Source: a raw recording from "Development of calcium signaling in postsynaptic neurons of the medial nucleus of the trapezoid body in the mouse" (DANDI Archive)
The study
The authors image calcium in neurons of the medial nucleus of the trapezoid body (MNTB), an auditory brainstem relay driven by the calyx of Held, in slices from mice aged one day to three weeks (hearing onset about day 12), while giving receptor agonists or trains of electrical stimuli.

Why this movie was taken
It is one of many recordings made to compare receptor-driven calcium signals across ages; it was not selected for what it shows and may be uneventful. Female mouse, postnatal day 8; NMDA, an agonist of NMDA-type glutamate receptors, was applied, but times and doses are not stored. Widefield GCaMP fluorescence, brighter when calcium rises. Left: fluorescence, not bleach-corrected. Right: change from each pixel's first 40 s, roughly bleach-corrected (dark grey none, black -6.7%, white +20%), smoothed, background not subtracted. There, paired light and dark edges suggest tissue movement, slowly darkening cells may be bleaching, and bands or uniform shifts may be optical. No motion correction. 100 frames, every second raw frame, about 6 s apart, 0 to 595.2 s; pixels binned 4x4. No scale; the picture may be rotated or mirrored.

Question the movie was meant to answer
Does calcium change in MNTB neurons at this age when NMDA is applied, and if so in which cells, when and for how long?

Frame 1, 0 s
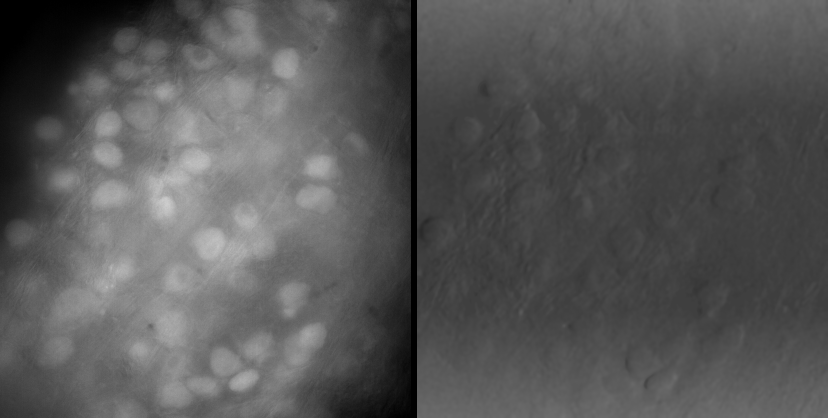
The neurons of the MNTB are at rest in this frame, as far as one frame can show. Several dozen rounded GCaMP-filled somata, probably mostly principal cells, lie among streaks that are probably axon bundles and neuropil. A few show a dimmer centre, consistent with a nucleus that excludes the sensor. Brightness differs between cells, but expression, depth and resting calcium all contribute, so a bright soma is not necessarily an active one.

From other work, each principal neuron typically receives one giant glutamatergic terminal, the calyx of Held, from the opposite cochlear nucleus, and sends glycinergic inhibition to other auditory brainstem nuclei. At postnatal day 8 the ears are still closed to airborne sound; in the intact animal, bursts generated in the cochlea drive this pathway. NMDA receptors are present at these young synapses, although studies disagree on how far they decline with maturation. In rat pups of about this age the calyx itself also carries them [PMC5541344].

Bath NMDA tests those receptors directly. Calcium should enter through their channels, and depolarization could relieve magnesium block and open voltage-gated calcium channels, adding to the rise.

No soma yet stands out as a filled bright patch in the change map. It holds only thin paired edges around cells and fibres, suggesting slight tissue displacement, and broad optical bands, so nothing here indicates a calcium response.

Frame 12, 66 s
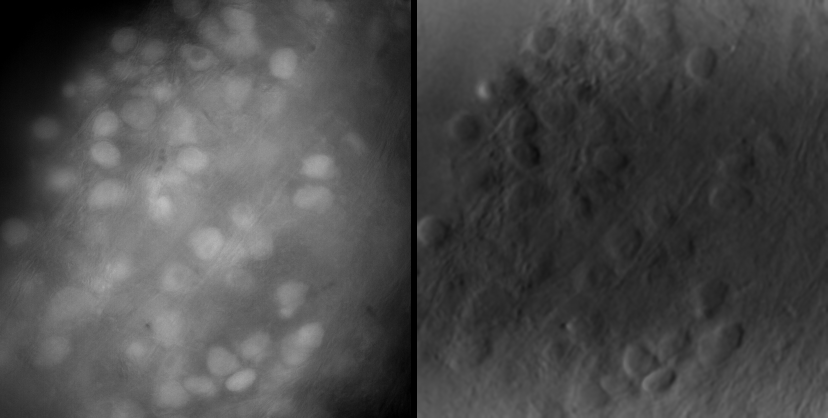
The MNTB neurons show no calcium response that I can separate from tissue movement through 66 s. The slice creeps steadily in one direction, carrying somata and fibres together by a small fraction of a cell width. Each soma therefore gains a light leading edge and a dark trailing edge that strengthen from about 36 s. The brightest spot, a small soma at the nucleus's margin, sits beside a dark patch and grows along with these edges, so displacement explains it better than calcium entry.

Several somata near that margin also darken slightly across their interiors. Bleaching or a focus change probably accounts for this; a small fall in resting calcium cannot be excluded, but NMDA receptor opening should do the opposite.

Either NMDA has not yet reached these cells or any response is too small to detect here. Without the application time, this quiet stretch cannot be read as missing receptors.

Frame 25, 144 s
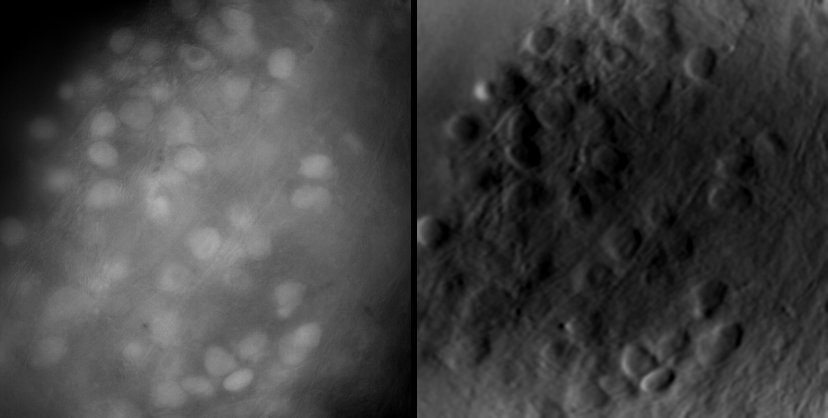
The MNTB neurons still show no calcium rise through 144 s. No soma brightens across its whole interior, as a cell filling with calcium through NMDA receptors should. The slice keeps creeping the same way, carrying somata and fibres together by roughly a further tenth of a cell width, and the paired edges deepen with it. The clustered neurons at one end of the nucleus and the small bright soma at its margin strengthen in step with that drift, so neither counts as a response.

The nucleus also darkens gradually, in the tissue between somata as well as in the cells. A shared, slow decline without a clear onset fits sensor bleaching that the rough correction leaves behind, perhaps with some focus drift. A fall in resting calcium is possible but less likely to be so uniform.

This decline could hide a small, slow rise, but a large, synchronous NMDA response should stand out against it. Probably the agonist has not yet acted on these cells.

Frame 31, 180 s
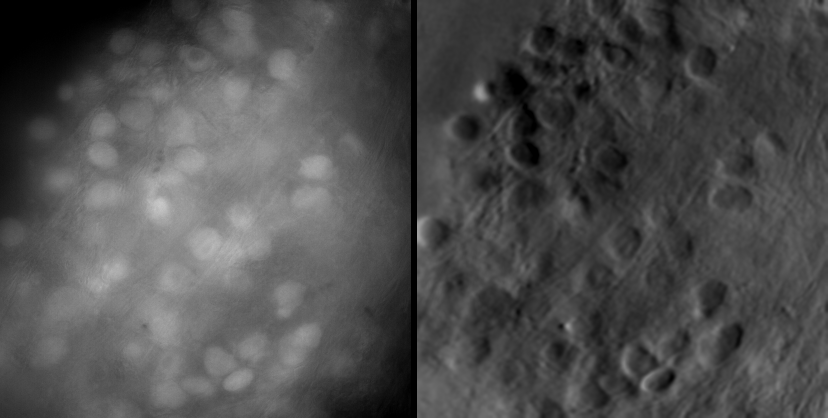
The MNTB is now probably starting to respond to NMDA. Fluorescence in the middle of the nucleus stops fading between about 150 and 168 s, then climbs by roughly 1% at 174 s and 3% at 180 s, in the tissue between somata and in cells across the nucleus. The sudden darkening of both ends near 150 s is a separate matter: the middle takes no part in it, and it matches the optical bands that came and went earlier.

A few somata already rise above the haze around them, even allowing for the creep of the slice. The bright central soma, one near the lower fibre bundles and a blurred cell just beyond the clustered neurons each gain an extra 1.5 to 2% by 180 s. Drift only trades light between edges, and bleaching only darkens. Many sharply focused neurons, especially at the margin, gain no more than the haze over them.

NMDA is probably just arriving, with dendrites, fibres and out-of-focus cells supplying most of the diffuse signal and some somata taking up calcium alongside them. A focus change could contribute, so persistence is still needed to confirm it.

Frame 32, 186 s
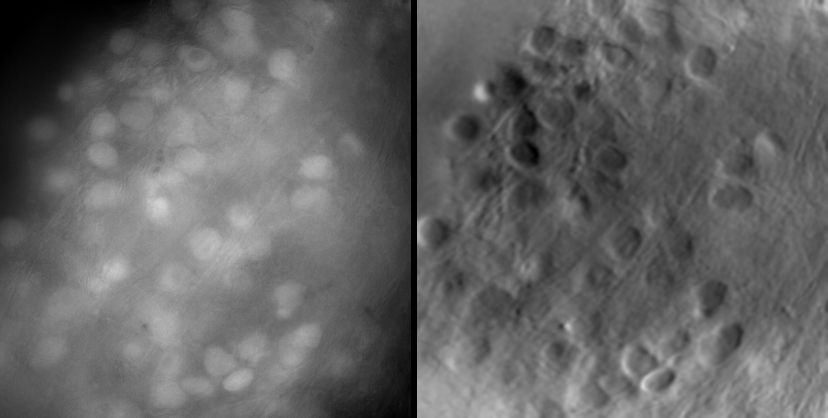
The MNTB goes on responding, with calcium probably rising both in some somata and in the tissue around them. Within about 6 s the middle of the nucleus climbs by roughly another 2%, continuing the rise of the preceding frames. The much stronger brightening of both ends, including the dim area beyond the margin, has the shape of the horizontal bands that flickered before any response. Most of it is therefore optical, and it does not show that the clustered end leads.

Under that band, some cells gain more than their surroundings, which a band lighting soma and neuropil alike cannot explain. The soma near the lower fibre bundles is clearest, about 3% above its haze. The blurred cell beyond the clustered neurons, a soma beside the axon streaks and two somata among the clustered neurons gain about 1.5 to 3%.

Most sharply focused neurons brighten only as much as the haze over them, and those at the margin remain darkest. Calcium is probably rising in dendrites, fibres and deeper cells as well as in these few somata. Uneven drug access, receptor number or cell condition could set them apart.

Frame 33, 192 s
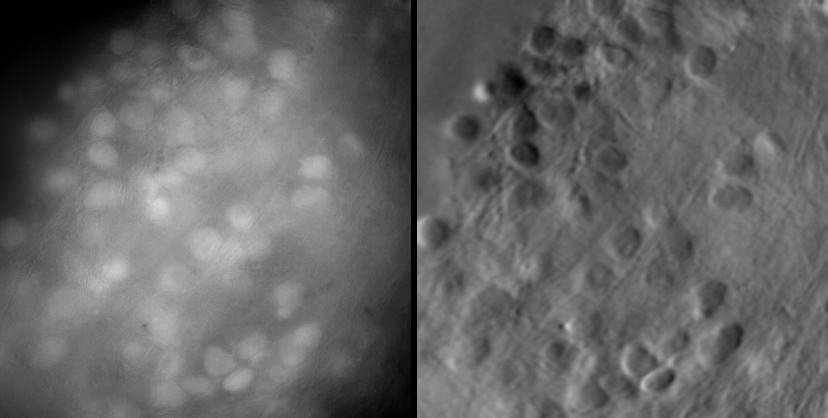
The MNTB response keeps building through 192 s. The middle of the nucleus gains about another 2%, at the pace of the last few frames, in the tissue between somata and in cells alike. The clustered end and the dim tissue beyond the opposite margin fall back, but they do so together while the middle climbs, so this is the optical band of 186 s fading. The two clustered somata that had gained keep their lead over the tissue around them, so nothing suggests that calcium is falling there.

A rise sustained over several frames is what bath NMDA should give while the agonist accumulates and holds receptors open. Two more somata, one touching the bright central cell and one toward the upper margin, begin to exceed their haze. Most of the gain still comes from the diffuse signal, probably dendrites, fibres and neurons below focus.

Most sharply focused neurons keep dark interiors and drift edges. They lighten only with the haze over them and show no calcium entry of their own.

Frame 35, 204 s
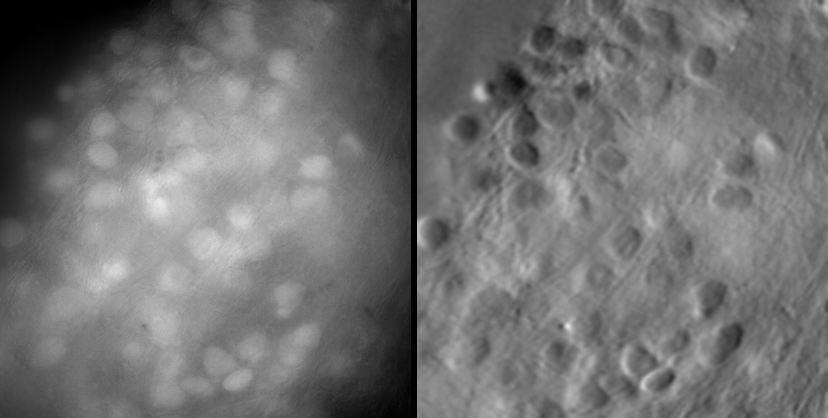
The middle of the MNTB is taking up calcium, very probably, with most of the signal from structures outside the sharp focal plane. The gain there grows at 198 s and again by 204 s, reaching about 11% above its level before the rise, so it has lasted and built, as a response to bath NMDA should. It is also becoming patchy: a blurred, roughly soma-sized spot emerges in the central tissue toward the axon-streak side, and the area around the bright central soma lightens further. Such spots fit neurons below focus, or dense dendrites, filling with calcium.

Most sharply focused somata in the middle lighten no more than the haze over them, so their own calcium entry is unproven. Marginal neurons stay dark. The clustered end as a whole gains less than the middle, but two of its somata and the blurred cell just beyond them hold 2 to 3% above the tissue around them, so that end is not silent. Superficial cells may be less healthy or less responsive, which is a guess.

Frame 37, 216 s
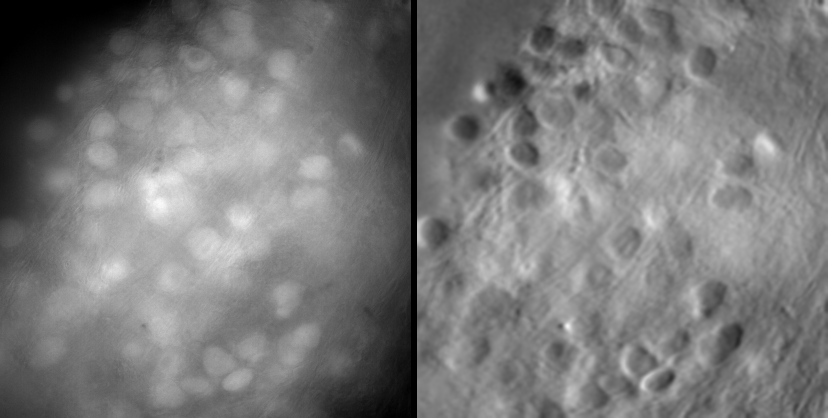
More individual neurons now stand out from the diffuse calcium rise in the middle of the MNTB. The gain builds through 210 and 216 s, most clearly around the bright central soma, at another bright soma nearby, and in the cell beside the axon streaks, which is now about 5% above its haze. A soma-sized patch also strengthens toward the upper margin, over a cell that is bright in the fluorescence image. Drift alone is a poor explanation, because the paired edges of marginal and clustered neurons hardly change over these 12 s.

The gain has lasted, and it differs between neighbouring cells, as uneven NMDA access, receptor number or cell health could produce. Surrounding haze continues to lighten and partly absorbs the blurred spot seen earlier, so dendrites and deeper neurons probably still contribute most. Many sharp somata remain darker than the tissue around them, and the marginal cells show no rise of their own. The response is therefore gradual and partial, without a synchronous filling of the nucleus.

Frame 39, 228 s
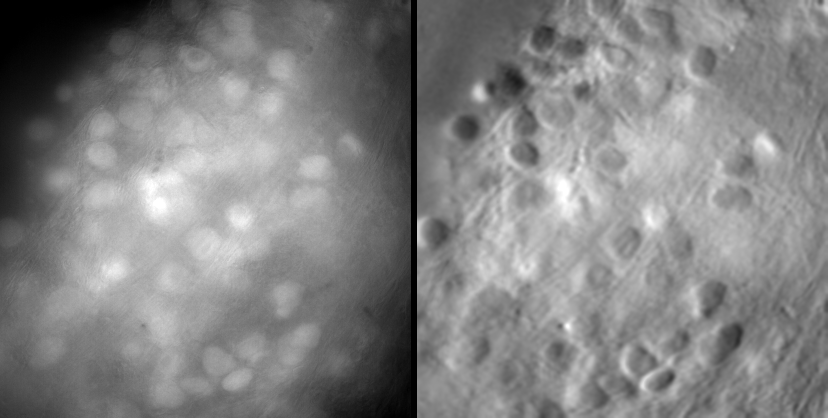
Calcium is now very likely rising in a small set of MNTB neurons. Through 222 and 228 s, the bright central soma and its neighbour keep gaining, and the neighbour's signal has become a rounded patch filling most of its cell body, which also stands out more in the fluorescence image. Drift edges would not produce a cell-filling signal like this. The cell toward the upper margin also strengthens, and a bright soma on the far side of the nucleus, near the lower fibre bundles, keeps gaining too. These cells now stand about 3 to 6% above the haze around them.

The gradual build fits NMDA accumulating in the slice and holding receptors open, probably with some voltage-gated calcium entry, although these frames cannot separate the two sources. The central haze rises only modestly over this interval, so the responding cells increasingly stand apart from it.

Most sharply focused neurons, including most of the marginal and clustered ones, still show no rise of their own. Two clustered somata keep the small lead they gained earlier, and a blurred neuron at the margin just begins to brighten. Different receptor content, health or drug access could explain the contrast, but I cannot tell which.

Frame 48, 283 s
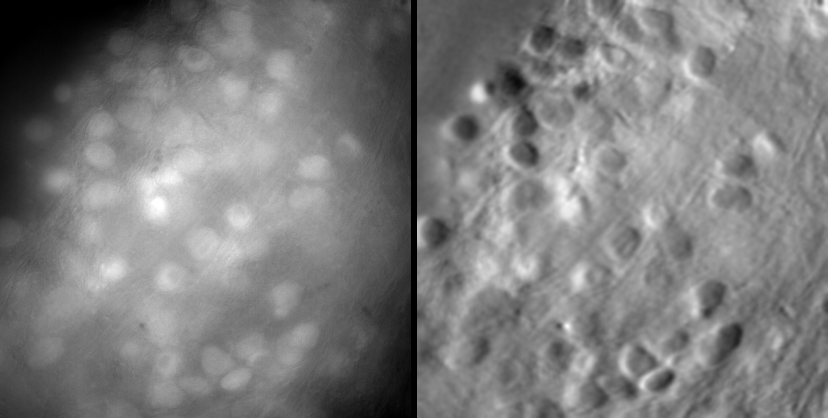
Calcium peaks in most responding MNTB neurons during this interval and a second group of cells joins late, so the nucleus does not keep one time. The diffuse central signal peaks at about 234 to 240 s, roughly 16% above its level before the rise. The bright central soma's neighbour peaks by about 234 s, the soma near the lower fibre bundles at about 246 s, and the central soma and the tissue touching it at about 240 to 259 s.

A blurred neuron at the margin climbs steeply between 228 and 246 s. At the clustered end two somata step up again between about 234 and 253 s, one of them ring-shaped around a dim, nucleus-like centre, and a blurred cell beyond them brightens too. Another cell below the centre starts only at 277 to 283 s. Staggered peaks suggest uneven drug access or secondary firing, and argue against a shared optical change.

The diffuse gain and the early cells then recede slowly. Pumps and mitochondria probably clear calcium as NMDA washes out or its receptors desensitize; without the application time I cannot choose. A one-frame drop of about 1% at 265 s covers the whole field, so it is probably a light change. Most sharply focused marginal and clustered neurons still show no rise of their own.

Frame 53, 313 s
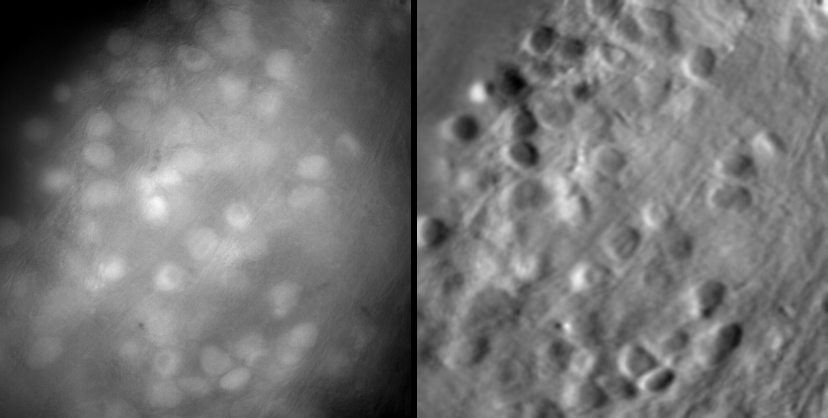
The MNTB response keeps winding down through 313 s, slowly and without any new neuron joining. The bright central soma and the tissue touching it lose gain gradually, as do the soma near the lower fibre bundles and the neuron at the margin, and the central haze fades with them. None has a second rise, so calcium is probably being cleared faster than it enters, as NMDA leaves or its receptors desensitize. Residual bleaching may add to the shared part of this fall. The two clustered somata that responded hold most of their lead.

The late cell below the centre behaves differently: it gains until about 301 s and holds that level through 313 s while its neighbours decline. In the change map the gain looks one-sided, but once the creep of the slice is allowed for it covers the whole soma, about half as strong over its dim, off-centre nucleus. Displacement therefore does not explain it, and a late calcium transient confined mostly to the cytoplasm is the better reading. Most sharply focused marginal and clustered neurons remain unresponsive.

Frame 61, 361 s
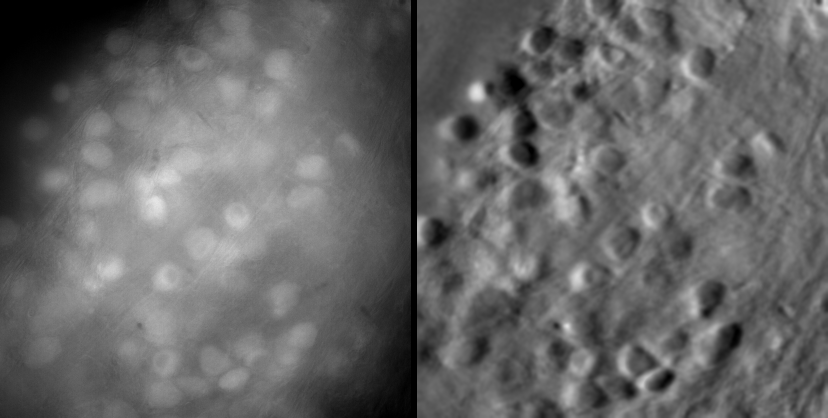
The responding MNTB neurons keep recovering through 361 s, and no neuron visibly joins or fires a second calcium rise. The bright central soma, the tissue touching it and the soma near the lower fibre bundles lose gain slowly, along with the central haze. Calcium clearance probably still exceeds entry, but the field darkens as a whole, so bleaching or a light or focus change also accounts for part of this slow fall.

The late cell below the centre, which was holding its signal at 313 s, now declines too, losing about a fifth of its lead over the surrounding tissue by 361 s. Its fall begins later than that of its neighbours and affects the whole soma, while the paired edges of marginal neurons stay strong. That supports a late calcium transient that has started to recover. The two responding clustered somata barely change their lead. Most sharply focused marginal and clustered neurons still show no rise, and their own brightness slips steadily relative to the haze, as bleaching would make it do.

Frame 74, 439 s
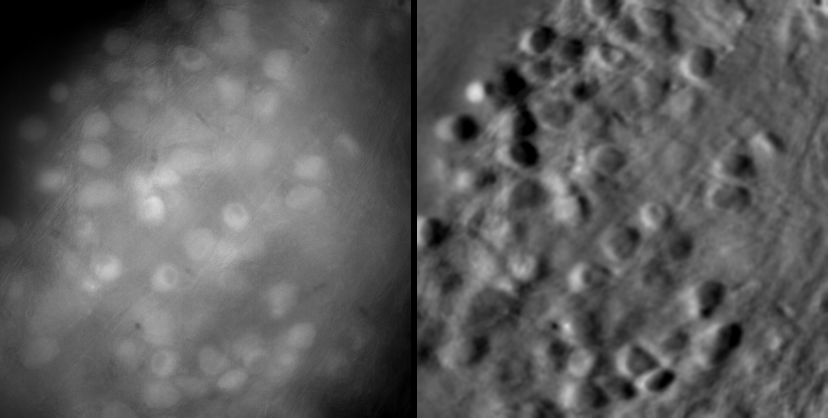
The MNTB response is now in a slow tail: over these 78 s no neuron joins and none shows a second calcium rise. The late cell below the centre goes on recovering but has not finished; about half of its peak lead over the surrounding tissue remains at 439 s. The central haze also darkens gradually, at a little over 1% per minute. That is slower than the fading before any response, so bleaching could account for most of it, with little calcium clearance left to see.

The bright central soma, the tissue touching it and the soma near the lower fibre bundles keep a modest gain that barely falls. Calcium there may be settling above its starting level, through lingering NMDA or slow extrusion. Allowing for drift does not remove this gain, but several responding cells now show sharper dim centres, so a focus change could be holding part of it up and incomplete recovery is unproven. Two clustered somata also keep their lead, one of them even increasing slightly, which fits focus better than calcium. Most other marginal and clustered neurons remain unresponsive.

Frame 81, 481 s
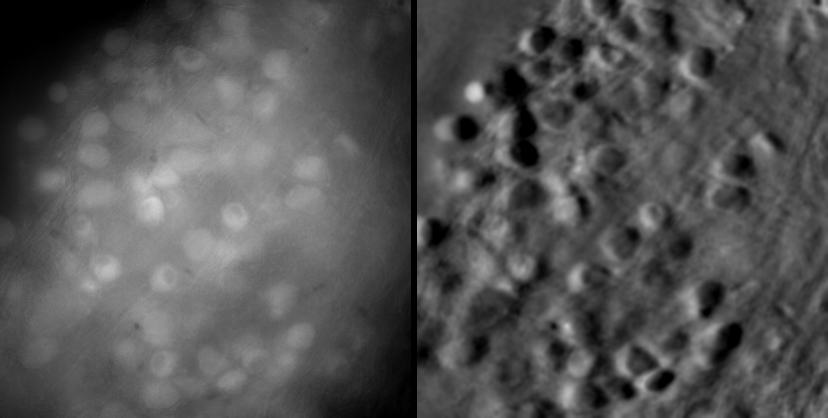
The MNTB stays in its slow tail through 481 s: no neuron joins, and none shows a second calcium rise. The haze between the central somata darkens a little further, with no lasting step. Slow clearance from dendrites and deeper cells could produce this, but darkening this gradual and shared fits residual bleaching or focus drift at least as well. The late cell below the centre continues to recover, while its neighbours hold steady.

The bright central soma, the soma near the lower fibre bundles and the blurred cell toward the upper margin keep a modest gain as the haze around them dims. That blurred cell is light across its width without a strong dark partner, so displacement explains it less easily than it does the central patch. Calcium there may not have fully returned to its starting level, though a small focus change could also sustain the signal. Two clustered somata and one marginal neuron that responded earlier keep a smaller or similar lead. The other marginal and clustered neurons keep their drift edges and still show no response.

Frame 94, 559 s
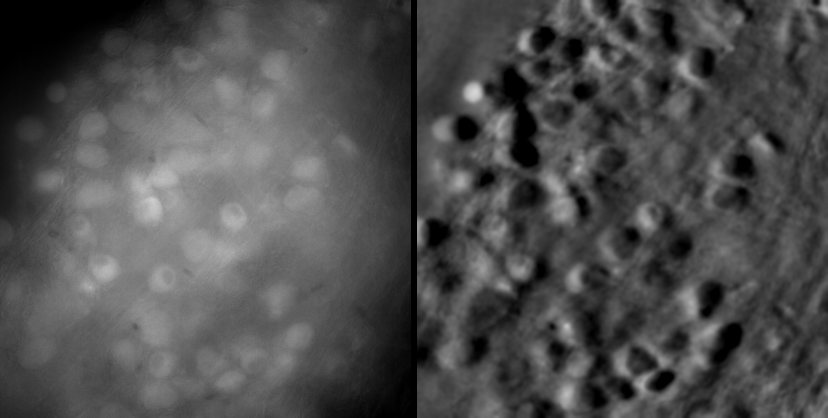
The MNTB neurons show no new calcium response through 559 s, and the slow tail continues. The opposite ends of the nucleus lighten briefly near 505 s and again, more weakly, near 523 s. Cells, the tissue between them and the dim area beyond the margin all lighten together while the middle hardly changes, and each gain is gone within a frame or two. Synchronous calcium entry would not be expected to include that dim area, so an illumination shift is the better explanation. It has the same shape as the bands before the response and the brief excess at both ends at 186 s.

The bright central soma and the soma near the lower fibre bundles keep their modest gain, and the haze darkens only slightly. The late cell below the centre has lost about three quarters of its peak lead, so its transient is nearly over. Slow calcium extrusion or lingering NMDA could hold the others above their starting level, but sharper dim centres in several of them point to a focus change that leaves incomplete recovery unproven. Except for the few that responded earlier, marginal and clustered neurons remain unresponsive.

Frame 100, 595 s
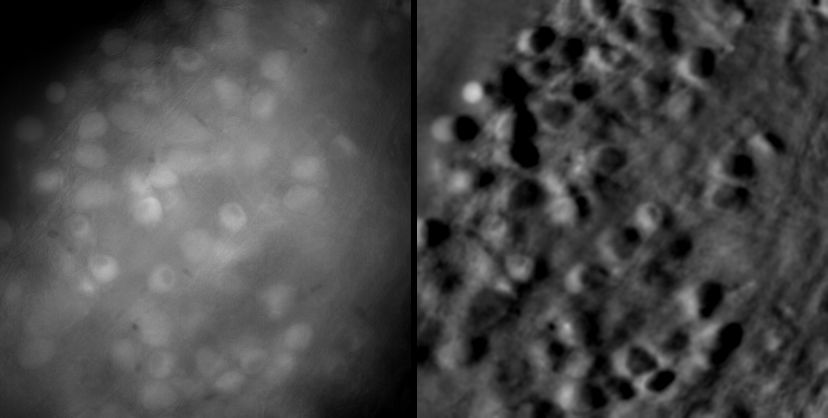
The MNTB neurons show no visible change in calcium from 559 to 595 s: no soma fills and none makes a second rise. The bright central soma, the soma near the lower fibre bundles and the blurred upper cell keep their modest gain, while the late cell below the centre is almost back to its starting level. Imperfect bleach correction and a focus change leave a lasting calcium elevation unproven in the others.

Over the whole recording, calcium very probably rose in the tissue across the nucleus and in at least a dozen neurons, mostly central but including two somata of the clustered end, cells just beyond it and a blurred neuron at the margin. The rise began at about 174 to 180 s. Most cells peaked between about 230 and 260 s, some joined only at 228 to 253 s, and the last peaked near 301 to 313 s. The signal fell quickly until about 360 s and slowly afterwards. That course fits NMDA receptor activation by a bath-applied agonist, but without the application time the link remains an inference. Most sharply focused marginal and clustered neurons showed no rise of their own, which does not show that they lack receptors.

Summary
MNTB principal neurons relay calyx of Held input and inhibit other auditory nuclei. At postnatal day 8, before hearing onset, their synapses carry NMDA receptors (from other work), so NMDA should admit calcium directly and, through depolarization, via voltage-gated channels.

Here no neuron showed a separable calcium response until about 174 s. Fluorescence then climbed steadily in the tissue across the nucleus, reaching about 16% above its earlier level in the middle at 234 to 240 s. Some somata rose above this haze from 174 to 192 s, and at least a dozen did so in all, by about 2 to 6%. Most were central, but two lay in the clustered group, two just beyond it and one at the margin. A second set rose at 228 to 253 s, and one cell below the centre only from 277 s. Decline was quickest until about 360 s and then slowed to a rate bleaching could explain. The brief excess at both ends at 186 s was an optical band.

Most sharply focused marginal and clustered neurons showed no rise of their own. The slice drifted throughout, by roughly two fifths of a cell width by 595 s, and focus probably shifted too. The map's bleaching correction also pulls its final level toward zero, so lasting calcium elevation is unproven.

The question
The movie answers partly. Calcium very probably rose across the nucleus and in at least a dozen neurons from about 174 to 180 s. The central signal stayed above half its peak from about 198 to 367 s, nearly three minutes. The best evidence is the 228 s frame, where the central somata brighten in the fluorescence image as well as in the change map, and a ring-shaped clustered soma that brightens by 253 s.

The course fits bath NMDA. In three other recordings at postnatal days 7 to 8, two with NMDA and one with AMPA, fluorescence reached a tenth of its rise at 150 to 174 s, close to the time here. None lacked an agonist, so without application times or an antagonist the cause is still inferred. Apparent non-responders may have had small rises hidden by haze and bleaching.

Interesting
1. The silent neurons I compared look bright and evenly filled, about 7 to 13% above their haze at rest. Most responders were dimmer, commonly 2 to 8%, and several show dim, nucleus-like centres. In neonatal cortical slices, GCaMP-filled neurons are calcium-loaded, lie mostly near the cut surface and do not respond to stimulation [PMC11232372]. Cell condition may therefore decide who responds. Low to moderate confidence, because focus also changes how filled a nucleus looks. Test with confocal imaging, a viability dye and patch recording.

2. A second group, a marginal neuron and cells at or beyond the clustered end, rises at 228 to 253 s, when the diffuse signal is already peaking. NMDA may reach them later, or excitation from other neurons may recruit them. Moderate confidence in the timing, low in the cause. Test with local NMDA puffs, with and without tetrodotoxin and the NMDA receptor blocker APV.

3. The cell below the centre starts about 100 s after the first responders, peaks roughly 50 to 70 s after most others and recovers almost fully by 595 s. Its gain is weaker over the nucleus, as a mainly cytoplasmic calcium signal would be. Uneven drug access, different receptor content or secondary synaptic excitation could delay it. High confidence in the delay, low in any cause. Test with repeated applications and blockers of other glutamate receptors, after registering the images.

